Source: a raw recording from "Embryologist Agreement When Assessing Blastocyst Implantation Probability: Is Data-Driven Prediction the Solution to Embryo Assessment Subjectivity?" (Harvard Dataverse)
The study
The deposit holds 143 time-lapse recordings, each of one human IVF embryo. Embryologists and a model graded the videos for implantation probability, and three embryologists also gave standard morphology scores. The study concerns how far assessors agree and whether data-driven prediction could help with subjectivity. There are no treatment or control groups.

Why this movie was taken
It is one of the recordings for grading, not chosen for any particular event; its grade and outcome are not given. It shows one living embryo in a round culture microwell of a time-lapse incubator (EmbryoScope-type, inferred). Grey is label-free transmitted light at one focal plane, so out-of-focus parts may be unclear; the large ring is the well wall. There are 353 frames, about 20 min apart (slightly uneven), from 0.2 h to 117.8 h on the instrument's clock (zero inferred to be insemination): frame 100 = 33.2 h, 200 = 66.7 h, 300 = 100.1 h. Pixel size, insemination method and culture conditions are unknown; no stimulus or treatment is recorded. The movie comes from compressed video, shrunk, with labels blanked and no registration. Abrupt whole-field changes of position, focus or brightness are probably from the instrument or dish handling.

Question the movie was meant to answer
How does this embryo's appearance change over the recording, if at all, and when, as an assessor grading it would need to judge?

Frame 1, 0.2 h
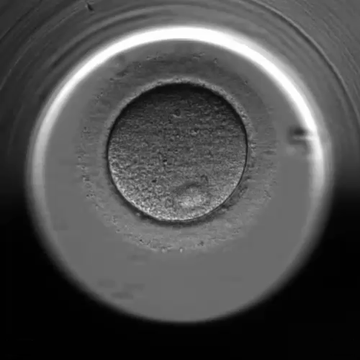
The system is a single human egg at the very start of development, an ooplasm packed with organelles and maternal RNA and protein inside a glycoprotein shell, the zona pellucida. In human eggs generally, sperm entry sets off calcium oscillations that release cortical granules and complete meiosis II. A second polar body is expelled, two pronuclei form and meet, and cleavage divides the cytoplasm without growth. Maternal stores run the first divisions, with major embryonic genome activation around the four- to eight-cell stage. Compaction and a blastocyst with a fluid cavity can follow by day five. The recording tests how far and how regularly this embryo goes, which is what a grader must judge.

Now it is one undivided cell. The ooplasm is round, finely granular and nearly fills the zona, leaving little perivitelline space, and I see no pronuclei, as expected minutes after insemination. The zona is a broad pale coat with a rough outer edge, and no cumulus mass surrounds it; a stripped egg this early suggests sperm injection, though the method isn't recorded. A smooth, shallow patch near one margin could be a polar body lying out of focus above or below the egg, or a local surface dip; this plane cannot decide. Fertilization itself is not yet demonstrated.

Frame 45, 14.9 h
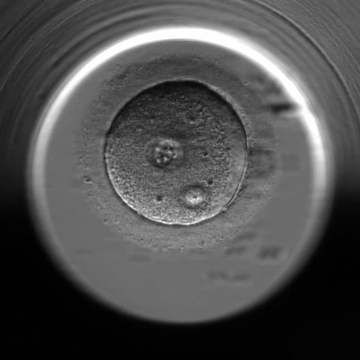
The egg has been activated and has become an interphase zygote, rebuilding nuclear envelopes around decondensing chromatin. A nuclear outline is emerging near the cell centre by about 6 h. From 7.2 to 10.5 h two round outlines overlap there, offset from each other and each containing nucleolar precursor bodies, so the zygote very probably has two pronuclei, one maternal and one paternal. They then lie almost over one another in depth, leaving one sharp profile with scattered precursor bodies and a fainter margin around it at 14.9 h.

The cytoplasm reorganizes at the same time: granules leave part of the cortex, exposing a clear rim by 9.9 h. In other human zygotes, microtubules growing from the sperm centrosome gather the pronuclei and organelles inward, and that is probably happening here.

The smooth patch near the margin persists and becomes rounder and more sharply outlined, which favours a polar body over a surface dip. A second pale patch lies near the site where the pronuclei form, clearest at 5.2–7.5 h and fading by about 9.5 h. It might be a fertilization cone or an out-of-focus second polar body, and its disappearance fits the cone somewhat better. The zygote has not yet entered mitosis.

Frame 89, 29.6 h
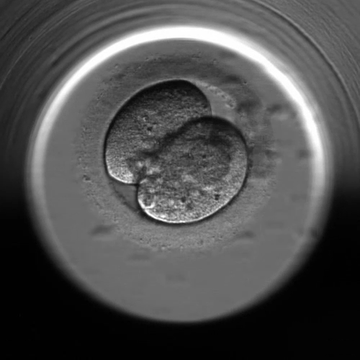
The zygote has completed its first mitosis and is now two cells. It remained in interphase to 22.2 h, with the nucleolar precursor bodies becoming fewer and more clustered as they probably fused. A second, wider outline ringed the sharper pronucleus at 19.9–22.2 h, as expected of two pronuclei stacked in depth.

The nuclear envelopes break down between 22.2 and 22.9 h. The clear cortical rim is then gone and the granules are evenly spread, as expected when CDK1 activity rises and interphase microtubules give way to a spindle. By 26.3 h, about three and a half hours later, an actomyosin ring has presumably cut the cell in two. The nearer blastomere is smooth at first, becomes mottled and knobbly from 26.6 to 27.3 h, probably from cortical blebbing, and is smoother by 29.6 h, with a granule-poor rim suggesting organelles are gathering inward again.

The blastomeres look broadly similar in size, though they overlap. Small globules persist at the cleft, either minor fragments or a displaced polar body; the earlier patch stays visible until the division and is no longer identifiable afterwards.

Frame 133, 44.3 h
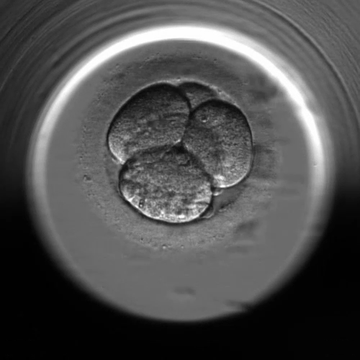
The embryo has passed through its second cell cycle and now appears to have four cells. In interphase, the farther blastomere forms one nucleus with several nucleolar precursor bodies, emerging at about 31.3 h and clear to 34.6 h. By 35.9 h that nucleus is no longer visible and the granules are evenly spread, which fits nuclear envelope breakdown about two hours before mitosis ends, though a shift out of focus could also hide it.

Both blastomeres then divide, the nearer by 38.0 h and the farther by about 39.3 h, so their cycles are closely matched, about 12–13 h after first cleavage. The cortex of the nearest daughter is knobbly at 39.3 h and calms by 44.3 h, repeating the probable post-cytokinesis blebbing. The daughters settle into a roughly tetrahedral packing, three in view and the fourth mostly hidden behind, so its size can't be judged.

A lobed body in the cleft at 34.6–37.6 h may be a polar body or fragment, or a blastomere bulging into view from another depth, since the hidden fourth cell later occupies the same place. Few small globules remain, so visible fragmentation is slight. From about 41 h a pale oval, probably a nucleus, lies in one blastomere and no further division shows by 44.3 h, consistent with another interphase.

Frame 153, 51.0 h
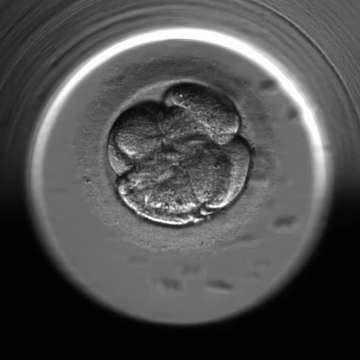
The embryo has entered its third cleavage round, splitting maternal cytoplasm into smaller blastomeres without visible growth inside the zona. Its four cells held their arrangement through 47.6 h. A pale oval in one blastomere, probably its nucleus, stays visible to 48.0 h and cannot be distinguished by 49.0 h, consistent with nuclear envelope breakdown, though a focus shift could hide it. By 48.6 h the cells look rounder and more sharply separated at their central junction, fitting the rise in cortical tension before mitosis.

The nearest blastomere appears to have divided by 50.0 h, leaving overlapping profiles and a knobbly margin that again suggests post-cytokinesis blebbing. Its neighbour is also being reshaped, while the third visible cell still looks whole; by 51.0 h a deep cleft marks that cell's division. The cycles are therefore close but not identical, each about 12 h after the previous round. I estimate six to eight cells; overlap prevents a firm count.

Small globules enlarge or come into view at the clefts from 46.6 h, suggesting limited fragmentation. In human embryos generally, major genome activation occurs around now, but these images cannot report transcription.

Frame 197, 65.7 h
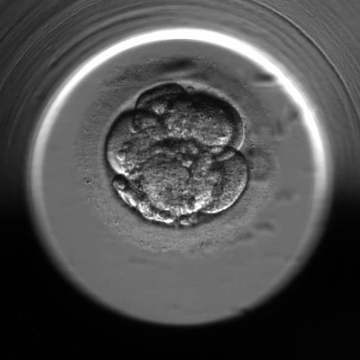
The embryo has finished its third cleavage round, then spends much of the interval in interphase before its cells begin to rearrange. By 53.3 h I see roughly eight overlapping blastomeres, though I can't count them firmly. Their general arrangement holds to about 60.7 h, giving time for DNA replication and, as known from other human embryos, rising use of embryonic transcripts.

From 60.7 to 65.7 h the cells slide and reshape. Two neighbours overlap in a lens-shaped profile at 63.3 h, and a broad, rounded cell fills the near centre by 65.7 h. Some internal boundaries blur, from either closer contact or overlap in depth. The outer cells still bulge separately, so the embryo has not compacted.

The margin opposite the domed top cell turns from smooth to knobbly by 65.7 h. This may be blebbing around a fourth-round division, but no furrow proves it. Persistent globules there, and others appearing between cells from 56.0 h, suggest fragmentation has increased modestly.

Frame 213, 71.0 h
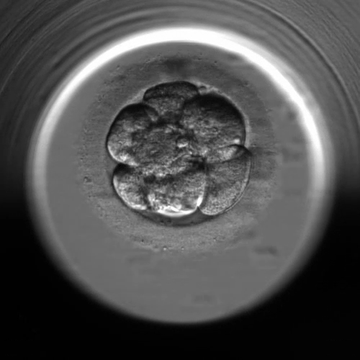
The embryo is probably entering its fourth cleavage round, with one cell leading. The broad near-central blastomere is rounded at 68.4 h. A notch cuts into its inner side from 68.7–69.0 h and deepens, and by 70.0 h an indentation opposes it and the cell is two-lobed, as expected if an actomyosin furrow ingressed from one side first. A short line already lay there at 65.7–68.4 h, so two overlapping cells drawing apart remains possible, though the progressive furrow makes division more likely. Its neighbours show no clear furrow, suggesting that the cell cycles are drifting apart.

The opposite margin stays knobbly through 70.4 h, so fragments or a persistently irregular cortex now seem at least as likely as the brief post-division blebbing I suggested. It looks smooth from 70.7 h, when the blastomeres form a rosette around a central cell. That change, within one 20-minute step, may partly reflect rotation or refocusing, so fragment loss isn't shown. I estimate eight to ten cells. Deep clefts still separate the outer cells, so compaction has not begun visibly.

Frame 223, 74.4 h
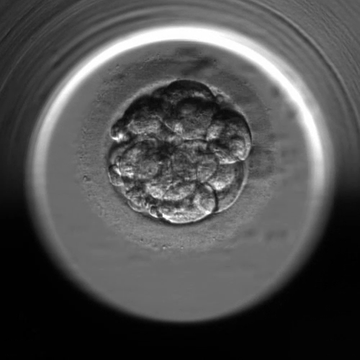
The embryo is now well into its fourth cleavage round, dividing cell after cell within about three hours. Near the centre, new junctions meet in a Y by 72.0 h, fitting daughters settling against each other after the division suspected earlier. The large blastomere beside the domed top cell still has a smooth outer edge at 72.7 h. By 73.4 h it has pulled away from the zona with a knobbly margin, and by 73.7 h a deep cleft separates rounded lobes there, as expected of mitotic rounding, cytokinesis and cortical blebbing. The big cell on its other side stays whole to 73.7 h, then is replaced by smaller profiles at 74.4 h. I estimate 12–16 cells, with heavy overlap.

Globules line the opposite margin again from 72.7 h, so the smooth edge at 71.0 h was probably rotation or focus, not fragment loss. Fragmentation looks modest but persistent. The rounder overall outline comes from smaller cells packing the zona; their borders remain distinct, so compaction isn't yet evident.

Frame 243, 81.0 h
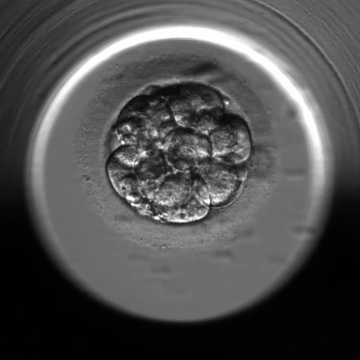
The embryo has finished most of the visible division burst and is settling into a more orderly cluster, probably mainly in interphase. The crowded lobes seen at 74.4 h give way by 76.7–77.7 h to smoother, rounder outer blastomeres around a distinct central cell, as expected when cortical tension evens out after cytokinesis. A faint ring in that central cell at 81.0 h could be a nucleus, or just an overlapping border.

The large outer cell beside the central one stays whole through 78.7 h, then looks narrower at 80.0–81.0 h as small profiles appear next to it. That could be a late division or cells sliding into view. Roughly 12–16 cells still seems reasonable.

The domed top cell broadens and the gap beside it shrinks by 81.0 h, perhaps an early increase in contact. In human embryos generally, actomyosin contractility and cadherin adhesion drive compaction, but here deep clefts and legible borders persist elsewhere, so it isn't established. The fragment cluster along the opposite margin also persists.

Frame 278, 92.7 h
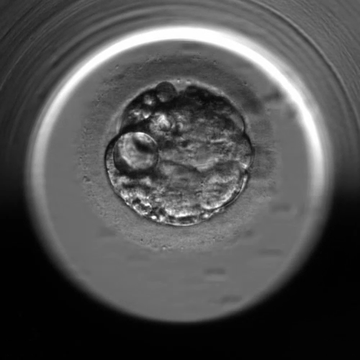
The embryo is compacting into a morula, with its blastomeres maximizing contact with one another. Borders are still legible at 83.1 h, blur from 85.1 h and are mostly lost across the main mass by 88.7–90.7 h. Outer clefts grow shallower while nearby globules stay sharp, so defocus alone can't explain it. In other human embryos, cortical actomyosin contractility drives this with cadherin adhesion, preparing for outer-cell polarity and epithelial sealing; neither is visible here.

Compaction is incomplete: a few curved borders and a notch remain, and rounded cells or fragments stay outside the mass beside the former domed cell. The marginal fragments persist too.

A smooth sphere grows within one outer lobe. It is traceable among other small rounded bodies from about 85–87 h, when it is roughly a fifth of the embryo's width, and reaches almost a third by 91–93 h. Gradual swelling favours a fluid-filled vacuole, perhaps enlarged by ion-driven water entry or fusion with the smaller bodies beside it. An early cavity or an excluded round cell remains possible, so blastocyst formation isn't established.

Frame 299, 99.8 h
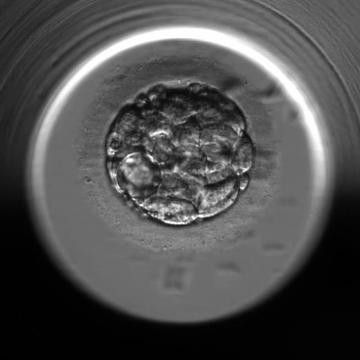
The embryo is remodelling its compacted mass, and its cells are becoming individually visible again. From 94.1 to 95.1 h the still-blurred mass draws in, leaving rounded cells or fragments between it and the zona on both flanks, as if poorly adhering bodies were being left outside. Rounded profiles emerge inside the mass by 96.4 h, short borders appear along its lower side at 98.4 h, and by 99.8 h many small, angular cells meet in the interior. Another round of division with transient loosening probably explains this, although no furrow is seen and a focus change could sharpen the borders. Two outer cells lie as flattened lenses against the zona, possibly beginning to spread as an epithelium; trophectoderm identity can't be read here.

The smooth sphere widens by about a fifth, mostly by 95.1 h, and holds that size to 98.4 h. It then loses about a fifth of its diameter by 99.8 h, roughly half its volume if spherical. Such rapid shrinkage fits a vacuole or small cavity losing fluid better than a solid cell, although a shift in depth could exaggerate it. The granular round body beside it, clear from 94.1 to 98.4 h, may be a poorly integrated cell. Marginal fragments persist, so blastocyst formation is still unproven.

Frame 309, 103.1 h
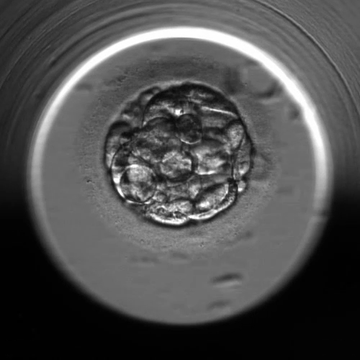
The embryo is probably starting to move fluid among or into its cells, but has not formed one clear blastocoel. From 101.4 h a round, sharply bounded body stands out near the centre, probably developing from the one under the bright arc at 99.8–100.4 h. It sits more centrally by 102.1 h and stays distinct to 103.1 h. It could be a vacuole, a small fluid pocket or a rounded cell. Beside it, at 103.1 h, a small, smooth, pale space lies between cells and may be the first pocket of the cavity. In other embryos, outer cells pump sodium inward and water follows, with tight junctions limiting leakage; small pockets can precede a single cavity.

The outer layer is reorganizing too. From 101.4 h, long smooth borders outline broad cells beneath the zona, and the marginal fragments lie outside this boundary, suggesting exclusion from the cohesive mass. Cells elsewhere remain flattened, consistent with epithelial spreading.

The earlier sphere narrows by about a tenth more by 100.4 h and then holds, so it is not growing into the cavity, and the embryo's outline does not expand. Early cavitation is therefore plausible, but vacuolation with rearrangement remains possible.

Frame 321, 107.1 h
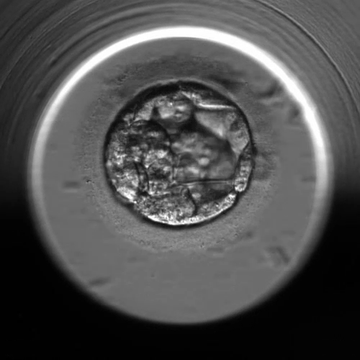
The embryo is now cavitating and becoming an early blastocyst. Fluid is collecting between cells on one side: a smooth space is clear by 103.4 h and enlarges through 104.4 h, and by 107.1 h it occupies roughly half the interior. Cells around it flatten into thin, angular wall cells meeting in tapered junctions, as expected of trophectoderm sealing and pumping ions inward with water following.

The remaining granular cells bank against the opposite side, with a domed edge facing the cavity. They may include the inner cell mass, but identity can't be read here. The central round body and the older sphere stay on this cellular side and lose their outlines by 107.1 h, so neither appears to have become the main cavity.

A thin line spans the cavity from 105.8 h, probably a stretched cell border or cytoplasmic bridge. The embryo now fills the zona more evenly and the marginal fragments are hard to distinguish, perhaps flattened. Its diameter has risen by only 1–2%, much of it from filling in surface clefts, so expansion has barely begun.

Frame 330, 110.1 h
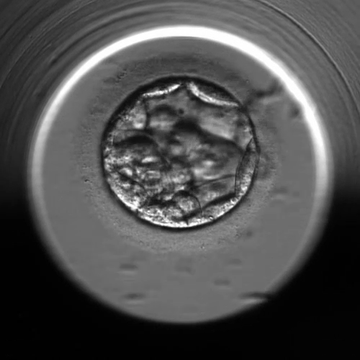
The early blastocyst is enlarging its cavity and has begun to expand. By 107.8 h the granular cell area next to the cavity has given way to open space bounded by thin wall cells, and fluid now fills roughly two-thirds of the visible interior. These cells lie as flattened lenses meeting at pointed junctions, as expected of trophectoderm stretched by fluid it pumps inward and retains with tight junctions.

The embryo's diameter creeps up by about 2% to 109.1 h, then rises by a further 3–4% by 110.1 h, roughly 8–12% in volume over that hour if it is spherical. The zona has narrowed only slightly as the embryo presses into it.

The granular cells stay banked on the opposite side, but their domed edge blurs, so a compact inner cell mass can't be distinguished. The thin strand is hard to follow at 107.8–108.4 h, then returns at an angle, so it probably shifted in depth. A small rounded cell at the lower wall from 109.4 h could be a recent daughter, but no furrow shows.

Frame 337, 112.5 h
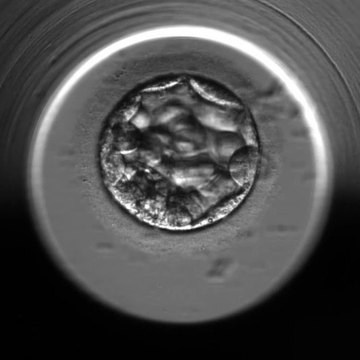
The early blastocyst keeps expanding, but not steadily: it makes its first small contraction while single wall cells round up, probably to divide. Diameter rises to 110.8 h, falls by about 2–3% by 111.1 h, roughly 7–9% in volume if spherical, and regains its earlier size by 112.1 h, ending about 3% wider than at 110.1 h. Fluid therefore escapes briefly, or the wall tightens, before pumping wins again. On the wall beside the granular cells, one cell rounds at just this time, 110.8–111.1 h, and flatter, angular profiles then occupy its place. Division there could have loosened the seal, but that is a guess. A dark, rounded cell stands beside them by 112.1 h, perhaps a daughter or a neighbour moving into focus.

The wall cell facing the granular mass across the cavity stays a flattened lens to 111.8 h. By 112.1 h it has drawn in from its pointed ends and bulges into the fluid as a dome, rounder still at 112.5 h. That switch within about 20 minutes fits mitotic rounding, in which cortical actomyosin stiffens and adhesions partly loosen. No furrow or spindle is visible, so a local contraction remains possible.

Blurred polygonal outlines across the cavity are probably wall cells above or below focus. The remaining granular cells form a loose band rather than a compact inner cell mass, and the zona has begun to thin modestly.

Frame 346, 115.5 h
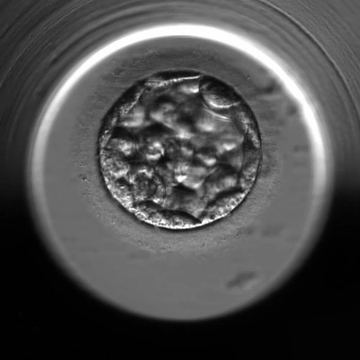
The blastocyst has undergone a second, larger contraction and refilled its cavity. Diameter holds to 113.1 h, falls by about 5–7% by 113.5–113.8 h (roughly 15–20% in volume if spherical), begins to recover after 114.1 h and is nearly restored by 115.1 h. This fast loss and slower refill suggest fluid escaping through briefly opened junctions, perhaps with actomyosin contraction, followed by renewed ion pumping. As the wall slackens its cells thicken, and its outline becomes notched and pulls in from the zona; they then flatten again. Clinical studies mostly reserve 'collapse' for a 50% volume loss or wide detachment from the zona, and call losses below 20% weak contractions [PMC10546075], so this is at the strong end of weak.

The domed wall cell had rounded nearly an hour and a half before. In mouse blastocysts, mitotic rounding can loosen seals, so it may have been the leak site, but that is unproven. At 113.5–113.8 h overlapping round profiles occupy its place, then a smaller domed cell that flattens by 115.1 h; a division partly out of focus is possible, but no furrow shows. The upper lens-shaped cell becomes a dome from 114.1 h, perhaps entering mitosis.

Sharp round bodies in the cavity at 113.5–114.5 h may be blebs or loose cells brought into focus. The granular cells remain loose, with no compact inner cell mass.

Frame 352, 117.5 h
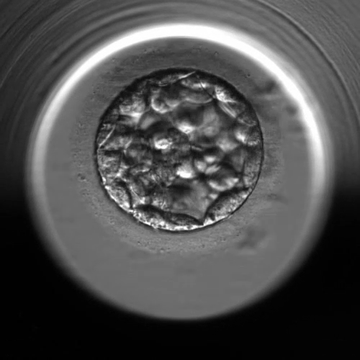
The blastocyst has gone through a third, smaller contraction and resumed expanding, while a wall cell probably divided. The upper domed cell stays rounded to 115.8 h. By 116.1 h its outline breaks up beside a small round profile, and by 116.5 h two or more flatter, overlapping cells occupy its place, fitting mitosis and daughters respreading into the epithelium, though I see no furrow. Diameter dips by about 3% at 116.1–116.5 h, then climbs to about 2% above its 115.5 h value by 117.5 h, the widest so far. The timing strengthens the idea that dividing wall cells briefly weaken the seal, but doesn't prove it. The recovery shows that fluid is again entering faster than it escapes, presumably through ion pumping.

More small, angular wall cells now ring the cavity, while lower neighbours stay flattened with pointed junctions. The round body among the granular cells loses its outline after 116.1 h. Those cells remain a loose, broad group, with no compact inner cell mass discernible in this plane. The zona ring is now about a fifth narrower than in the morula, a modest thinning as the embryo stretches it.

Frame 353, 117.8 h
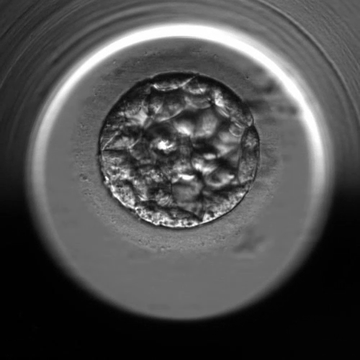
The blastocyst is contracting again, for the fourth time in under seven hours, so fluid is probably leaving its cavity faster than the wall pumps it in. Diameter falls by about 4–5% within about 20 minutes, roughly 12–14% in volume if spherical, reversing the regain noted at 117.5 h. The wall slackens as before: a notch appears between two neighbouring cells, one of which now bulges as a broad, granular lens, and the outline roughens on the cellular side. Junction leakage, actomyosin contraction or both could explain this. No wall cell is clearly rounding for mitosis beside the notch, so this episode adds no support for division as the cause.

The cavity remains open and ringed by angular wall cells, so the loss of fluid is only partial. The recording ends before any refilling. The grader is left with a cavitated, pulsating blastocyst, its granular cells still loosely grouped, without a discernible compact inner cell mass or hatching, inside a zona that has thinned only modestly.

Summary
A human egg turned its maternal cytoplasm into a fluid-filled epithelial vesicle. After activation it was an interphase zygote, with two overlapping pronuclear outlines by 7–10 h; their envelopes broke down between 22.2 and 22.9 h. Cleavage then partitioned the cytoplasm without growth: two cells by 26.3 h, apparently four by 39.3 h, roughly eight by 53.3 h, and an estimated 12–16 after a division burst at about 70–74 h. Blastomeres increased their contacts from about 83–85 h and formed an incompletely compacted morula by 88.7–92.7 h, leaving fragments and some rounded bodies at the margin. Borders reappeared by 99.8 h, and a cavity opened from about 103 h. Its wall cells flattened, as expected of trophectoderm that pumps ions inward, draws water after them and retains fluid behind tight junctions. The early blastocyst expanded slowly from about 107 h and clearly by 110 h, then contracted at 111.1, 113.5, 116.1 and 117.8 h, recovering after the first three. Pumping, sealing and lineage identity are inferred from other work.

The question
Yes, its appearance changes profoundly, and the movie answers the question clearly for stage and timing but only partly for quality. The 0.2 h frame shows one cell, 51.0 h the third cleavage round, 92.7 h an incompletely compacted morula with a smooth sphere and marginal fragments, 110.1 h an expanding cavity ringed by flattened wall cells, and 117.8 h a partly contracted blastocyst with more angular wall cells. Two pronuclei are very probable from their overlapping outlines. Exact counts after four cells, fragment volume and inner cell mass quality remain uncertain because cells overlap in one plane. The zona narrows by only about a fifth, and hatching is not seen. Grade, ploidy and implantation cannot be read from these frames.

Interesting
1. Repeated contractions: the blastocyst shrank four times in under seven hours, by about 7–20% of its volume each time (spherical estimate), the largest at 113.5 h. Wall cells rounded at or before the first two and another apparently divided during the third, so mitosis may weaken the seal; the fourth lacked this association. I am confident of the shrinkage, not its cause. Full collapse is linked to fewer euploid embryos and pregnancies, but most studies define it as a far larger loss than this [PMC10546075]. Membrane, junction and myosin imaging with a fluid tracer, at intervals of a minute or so, could test the cause.

2. A smooth sphere grew from about 85 h, before the main cavity, reached over a third of the embryo's width by 98.4 h, lost about half its volume within an hour and a half, and lost its outline by 107.1 h. It is probably a vacuole, perhaps from misdirected fluid transport, but could be a small early cavity or an excluded cell; my confidence is moderate. In other human embryos, vacuoles on days 3–4 accompany lower blastocyst formation but not altered ploidy or implantation [PMC9627164]. Membrane dye, nuclear staining and focal stacks would distinguish these.

3. Marginal globules persisted through compaction, and rounded bodies were left outside the mass at 94–95 h and 101.4 h. The embryo may exclude poorly adhesive fragments or cells, as proposed for vacuolated cells left out of compaction [PMC9627164]; confidence is low to moderate. DNA and E-cadherin staining, plus single-body sequencing, could test whether they are anucleate or aneuploid.

